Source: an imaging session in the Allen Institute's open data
# When the mouse stops running, its visual responses shrink: an hour with eight new pictures

A mouse meets eight pictures it has never seen, each flashed over and over. Early in the hour, cells in its primary visual cortex answer the second flash of a picture with 78% of their response to the first. Late in the hour they answer with 33%. It looks as though the circuit has learned the pictures and now dismisses a repeat at once.

Much of that appearance comes from what the animal is doing. It began the hour standing and ended it running. Running boosts visual responses, and a running mouse brakes to drink its reward. When it missed a change late in the hour and kept going, the second response was back at 82%. The circuit's own adaptation to a picture went on building for about half a minute. That could be seen because this mouse was impatient enough to keep single pictures on the screen for up to three minutes.

## The circuit and the animal

The recording follows 549 excitatory cells 175 micrometres deep, in layer 2/3 of primary visual cortex, in a seven-month-old male mouse head-fixed on a running wheel. Cells in this layer combine visual input with signals about movement and arousal and pass the result to higher visual areas. They carried the slow calcium indicator GCaMP6s, which brightens when a cell fires, and were imaged 31 times a second for the Allen Institute's Visual Behavior project.

A picture flashed for a quarter of a second every three quarters of a second, with grey in between. The mouse earned water by licking when the picture changed, and the first five changes brought water for free. An early lick postponed the change, and occasionally a flash was omitted. The animal had learned the task on other pictures, and this was its first day with these. Below, a "series" means all the consecutive flashes of one picture.

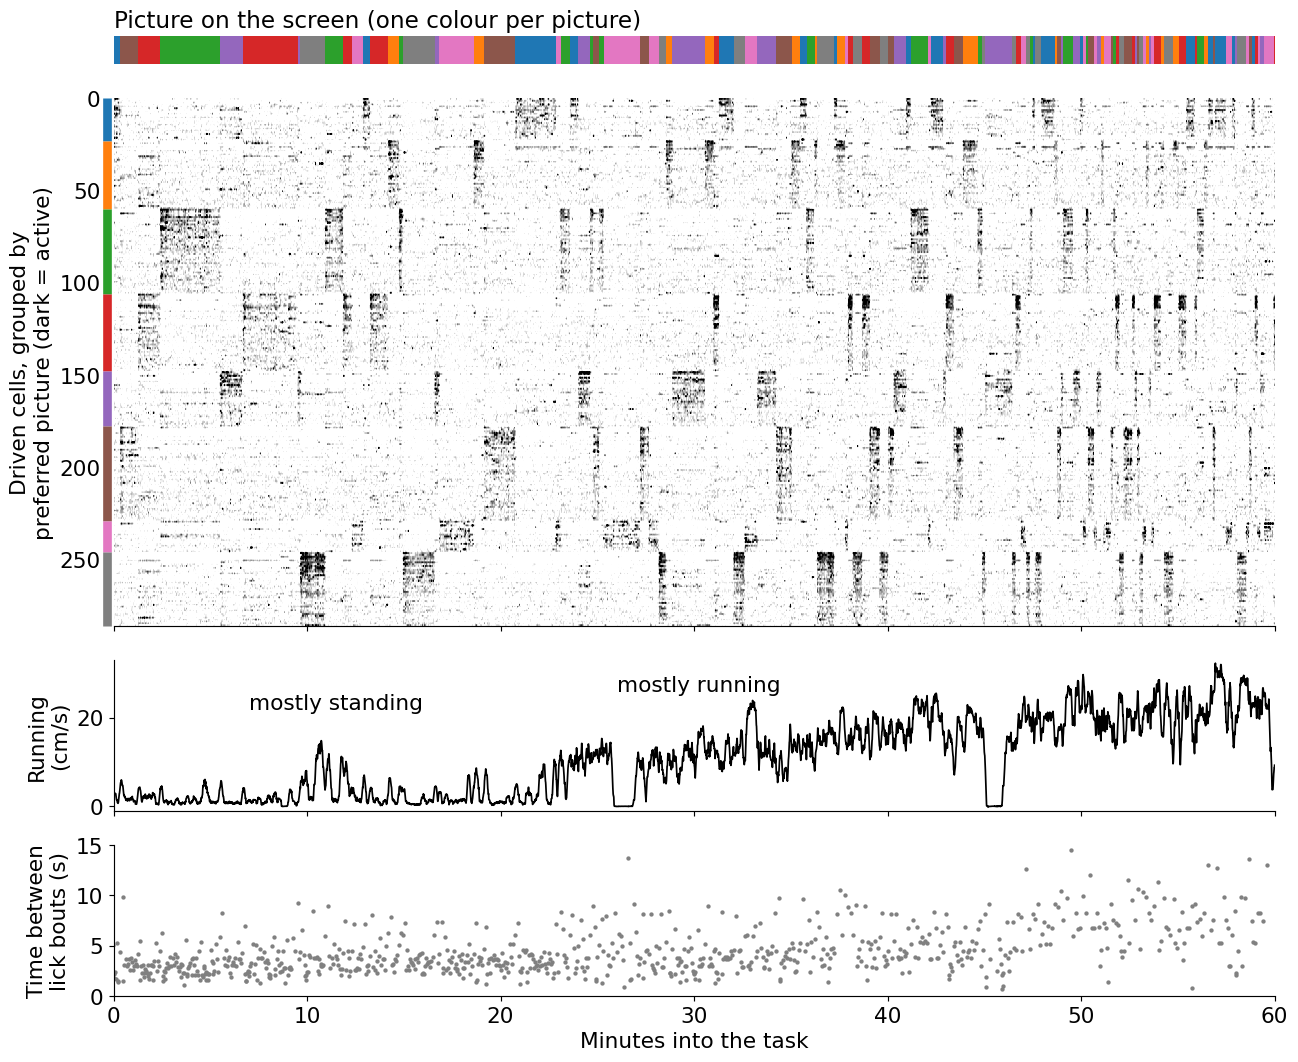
The figure shows the whole hour. For the first 23 minutes the mouse mostly stood, averaging 2.6 cm/s, and started a bout of licking about every 3.1 seconds. It had kept nearly the same loose rhythm, 3.3 seconds, in front of a blank screen before the task. Its early licks cancelled 817 of the session's 960 trials.

Then it began to run, averaging 16 cm/s for the rest of the hour, and its pupil widened by a quarter. In the last 18 minutes it licked only every 6 seconds, and the median series shrank from about 75 flashes to 14. It was watching as well as keeping time. It licked at 91% of changes, against 26% of repeats that came after a similar wait.

## Each picture has its own small group of cells

About half the cells, 286 of 549, brightened reliably and by at least 1% for one or more pictures. Of these driven cells, 177 answered only one picture and 83 answered two. Each picture recruited 30 to 73 cells, or 5 to 13% of the population. Sorted by favourite picture, they form the dark blocks in the figure. "The response" below means the average response of the group belonging to the picture on screen.

The groups began to respond about 80 milliseconds after a picture appeared. A single flash of population activity identified the picture 94% of the time in series held out for testing, where chance is 12.5%. Beyond immediate neighbours, cells with different preferences were mixed evenly. This is the usual sparse code of the upper layers, probably arising because each cell needs a particular pattern in its own small patch of the visual field.

The number of driven cells is approximate. Cell bodies sit in neuropil, the mesh of axons and dendrites, which itself brightens with every flash. With hardly any of that glow removed, 544 cells appeared driven. A conventional fixed correction left 235, and a severe one 117.

## Stopping takes away about a third of the response

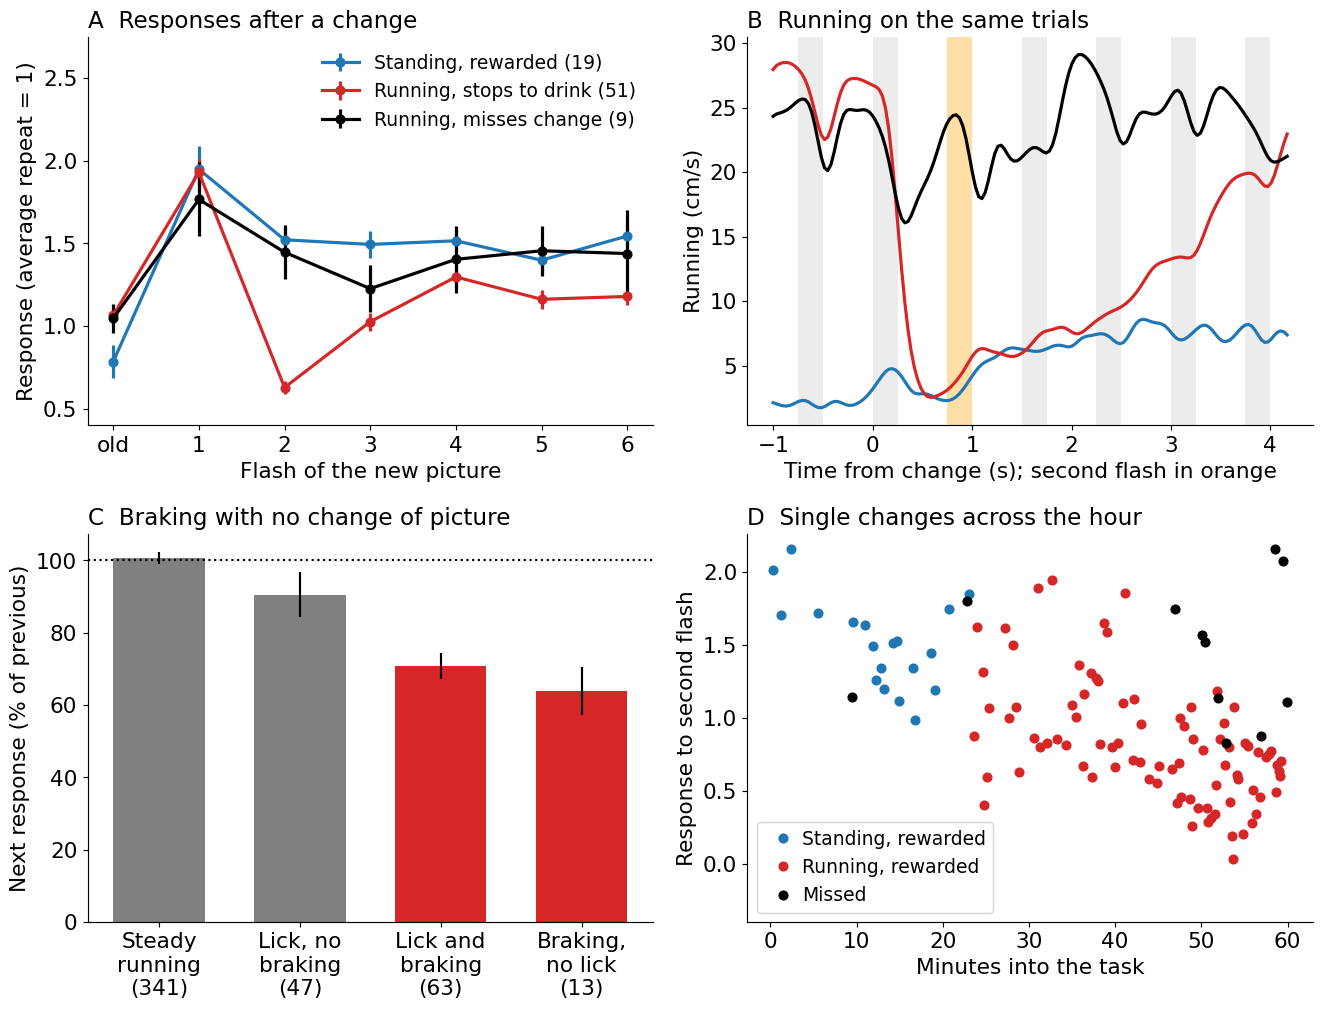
A new picture evoked about twice the response of the repeat just before it, and its first-flash response showed no overall trend across the hour. What changed was the second flash (panel A, with standard errors). On 19 rewarded changes while the mouse mostly stood, it kept 78% of the first response. On 51 rewarded changes in the last 18 minutes it kept 33%. The third and fourth responses then climbed again, which simple fatigue of cells or synapses would not produce.

On those late trials the mouse slowed from 26 to 4 cm/s just before the second flash (panel B). On nine missed changes in the same period it kept running, and the second flash kept 82%. The pictures were equally familiar on hits and misses, and the difference held when picture identity was taken into account. The exact percentages depend on the allowance made for the indicator's slow decay, but under every allowance tried, late hits fell far below both other kinds of trial.

Braking lowered responses without any change of picture or reward (panel C). During steady running, one repeat evoked 101% of the response to the one before. When the mouse shed more than 15 cm/s to make a mistaken lick, the next response fell to 71%. On 13 occasions when it braked that hard without licking, the response fell to 64%. Licks without braking left 90%, not a reliable drop.

What the cells lose is mainly the boost that running gives them, and it stays lost while the mouse is slow. Compared with nearby repeats during running, the first flash after a stop evoked 68%, and flashes from the third slow one onward evoked 69%. On the first flash after the mouse set off again, the response was back at 109%. The cells did not lose the picture, which could still be identified from 99% of second flashes.

Early in the hour the mouse was just as slow during the second flash, but it was stirring from rest. In that period, a repeat just after the start of a lick bout evoked about half as much again as one during quiet standing. Movement therefore probably props up the early 78%, just as its loss pulls down the late 33%.

Stopping is not the whole account. It removed about a third of an ordinary response, whereas second responses on late hits were less than half those on misses, and began to recover while the mouse was still slow. Among rewarded running trials, the dip also deepened with time (panel D), and the size of the slowdown added nothing once time was considered. Reward, satiety or real familiarity may supply the remainder.

Other work shows that running raises visual responses in this area (Niell and Stryker, 2010). One proposed route is through VIP interneurons, which inhibit other inhibitory cells (Fu and colleagues, 2014), although that account does not hold in all conditions (Pakan and colleagues, 2016). Whatever the route, the boost here came and went within about a second. No interneurons were recorded.

## Adaptation builds for half a minute, then reaches a floor

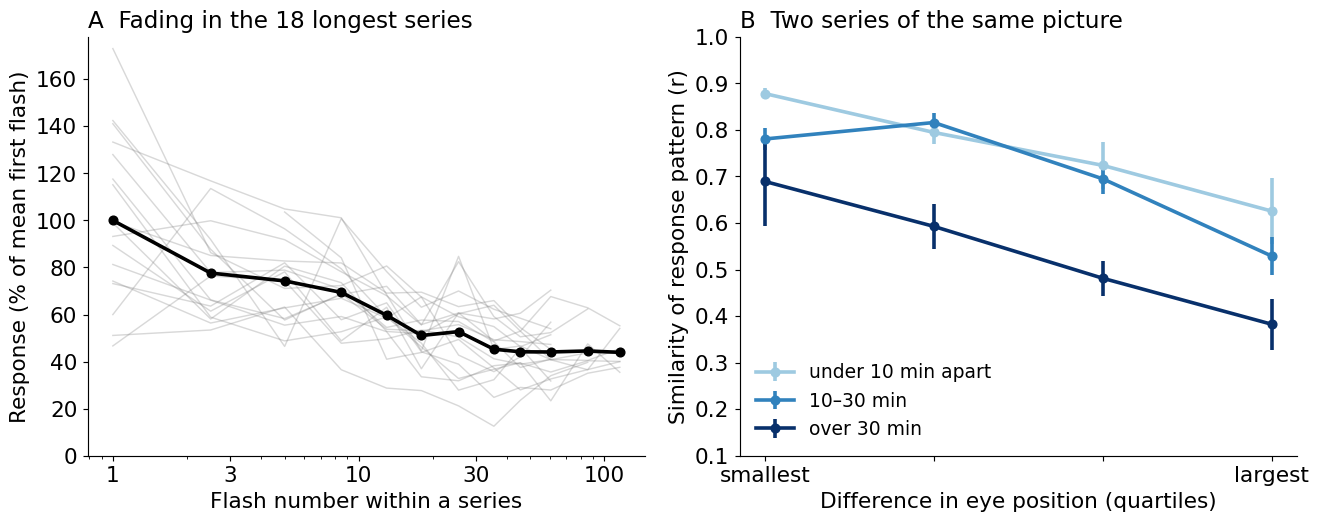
The mouse's impatience produced 18 series of at least 70 flashes, the longest with 246. In these, the response fell to 76% of its starting size over flashes 2 to 5, to 56% over flashes 11 to 20, and to 45% over flashes 31 to 50 (panel A). There it stayed. Beyond the hundredth flash, the population still identified the picture 82% of the time.

Only part of the decline was the fading excitement of a reward. Allowing for speed, pupil size and licking made it shallower, with a floor near 55%, and it appeared within stretches of running too. Most cells shared it: 60% of pairings between a driven cell and its picture weakened in both of two independent halves of the data, while 11% strengthened in both.

The loss was largely temporary. When the picture next returned, a median of three and a half minutes later, its first ten flashes evoked as much as they had at the start of the long series. There was only a hint of a lasting novelty effect. Across all cells, the second encounter with a picture evoked 14% less than the very first, with a drop for seven of eight pictures (p = 0.055).

The rise in running hid a slower loss. At equal running speed, responses to first flashes and repeats alike shrank by about a third over the hour. Habituation, waning thirst or drift in the recording could each contribute.

Synapses that weaken with use have been proposed as the memory behind this task (Hu and colleagues, 2021). A changed picture arrives through rested synapses and so stands out, with no need for a stored image to be compared with the new one. The present results fit that idea. They add a component that takes some 30 to 40 flashes to settle and spares about half the response.

## The code shifts with the position of the eye

A picture did not recruit its cells in the same proportions every time. For two series less than ten minutes apart, the pattern of response across the group had a correlation of 0.80. For series more than half an hour apart, it was 0.49. Such change is often called representational drift.

Eye position was a strong predictor of it (panel B). Among 405 pairs of series, the quarter with the most similar eye position had a correlation of 0.82, and the quarter with the least similar had 0.49. Those pairs were also further apart in time, but the effect held at short separations: within ten minutes, the figures were 0.88 and 0.63. None of 1,000 shuffles of eye position gave so strong a relation.

Single cells behaved accordingly. Within a series, about half responded more as the eye moved one way and half as it moved the other, and these preferences repeated in independent series (rank correlation 0.61). The likely mechanism is simple. Moving the eye slides the picture across the receptive fields, bringing a favoured feature into some and out of others.

Elapsed time still mattered after eye position and speed were allowed for, costing about 0.04 in correlation per ten minutes. That remainder could be plasticity or a slow shift of the imaging plane. It did little harm to the code, since a readout trained on the standing period identified 92% of later flashes. Arousal and running are known to contribute to apparent drift (Sadeh and Clopath, 2022). In this mouse, gaze contributed as well.

## A few cells fire in the gaps

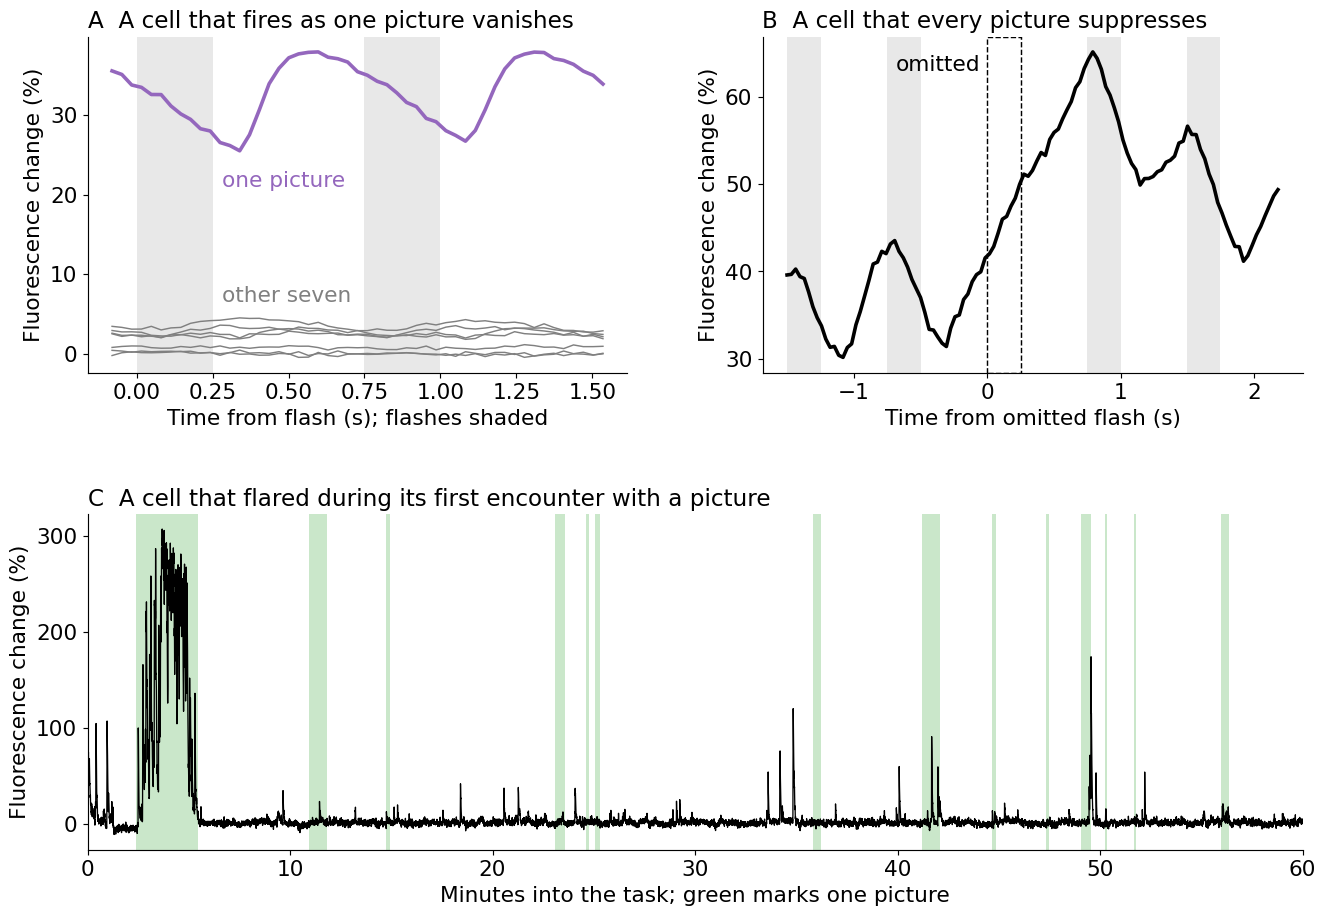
Thirty-three cells, 6% of the population, brightened early in the grey interval after a flash, whether little or much neuropil was removed. Their estimated firing peaked about 170 milliseconds after the picture vanished. They were as selective as the cells driven by picture onset, and 28 of them did this for just one picture (panel A). In held-out series, gap activity was about nine times greater after the preferred picture than after the others.

These cells carry the identity of a picture into the interval that the mouse must bridge. They are probably not holding it in memory, though. When an omission lengthened the gap, their activity fell to a quarter or less. More likely they rebound from picture-specific inhibition, or see the return to grey as a contrast step of the sign they prefer. Since every flash lasted equally long, a delayed response to its onset is also possible.

Clear suppression was rare. Forty cells dimmed during flashes, but only ten did so regardless of neuropil correction. Most of the ten were gap cells, so part of their dimming is just the decay of the previous gap's calcium. Inhibition of an already silent cell would be invisible to this method.

One cell dimmed for all eight pictures (panel B). It was among the most active cells in the field, about twice as active on a steady grey screen as during the task, and quietest during a natural film shown at the end. When a flash was omitted, its fluorescence went on climbing, by about 20% of the resting level, until the next picture cut it off. The climb began in the ordinary gap and showed no clear step when the picture was due. This looks like release from suppression, with no need for a prediction. The cell was also unusually bright at rest, so its physiology may be atypical.

It was the only cell with a robust rise during omissions. Eight others rose weakly, depending on the neuropil correction. VIP interneurons are known to ramp up during omissions in this task, chiefly when the pictures are familiar (Garrett and colleagues, 2020). The excitatory population here mostly fell quiet.

## One cell flared once

The oddest cell did the opposite of adapting (panel C). During the first appearance of one picture, which happened to be the 246-flash series, it started almost silent and built up in bursts for about 80 seconds. It spent about a minute in all more than 200% above resting fluorescence, rising in the gaps between flashes. Then it subsided while the picture was still being shown.

It averaged 144% above rest over that series. In the 13 later series of the same picture it never averaged more than 14%. It still produced occasional large transients, so it had neither died nor left the image. The later series were shorter and the mouse moved more in them, but two lasted 73 flashes, by which point the first flare was well under way.

Some layer 2/3 cells are known to grow more responsive during sustained stimulation, depending on the balance of their inhibitory inputs (Heintz and colleagues, 2022). This cell may have sensitised in that way and then had its excitability turned down by its own prolonged firing. That is a guess from one episode in one cell.

## Before a lick, the cortex stirs along with the body

The licks made in front of the blank screen show what precedes an action when there is nothing to see. Across 62 bouts, the neuropil reached a low point about one second before the tongue touched the spout, then brightened by 3%. The wheel began to turn about 0.6 seconds before the lick, so the cortex did not clearly lead the body.

At first sight 157 cells anticipated these licks, 107 by brightening and 50 by dimming. Many were probably artefacts. The brain shifted by about a third of a cell body's width just before each lick, and the most consistent signals came and went with that shift, faster than the indicator can decay. Only 26 of the 107 remained bright once the brain had settled. The neuropil did remain raised, in 90% of bouts. A real, diffuse signal therefore seems to accompany the action, probably reflecting movement or arousal input.

There was little sign that mistaken licks came from the cortex signalling a false change. In the standing mouse, flashes followed by such a lick evoked an early response 25% larger than comparable flashes. That fell to 15% when flashes with brain movement were set aside, and in the running mouse it was 4%, within noise.

Other mismatches point the same way. Missed changes evoked nearly as large a first response as detected ones, 1.8 against 1.9 times the average repeat, although nine misses could conceal a modest difference. And after waiting at least 2.25 seconds, the mouse licked at 64% of flashes that followed an omission, against 29% of ordinary repeats. Some of these licks were probably just postponed, since it licked at only 11% of the omissions themselves. Flashes after an omission evoked at most about a third more than usual, far short of the doubling at a real change.

In this one mouse, layer 2/3 reliably reported which picture was present and how recently it had been seen, in a form shaped by gaze and by movement. A real change doubled that report and nearly always drew a lick, but its size was a poor guide to the animal's mistakes. Those probably depended on circuits elsewhere, and on the three-second rhythm the mouse was already keeping before the first picture appeared.

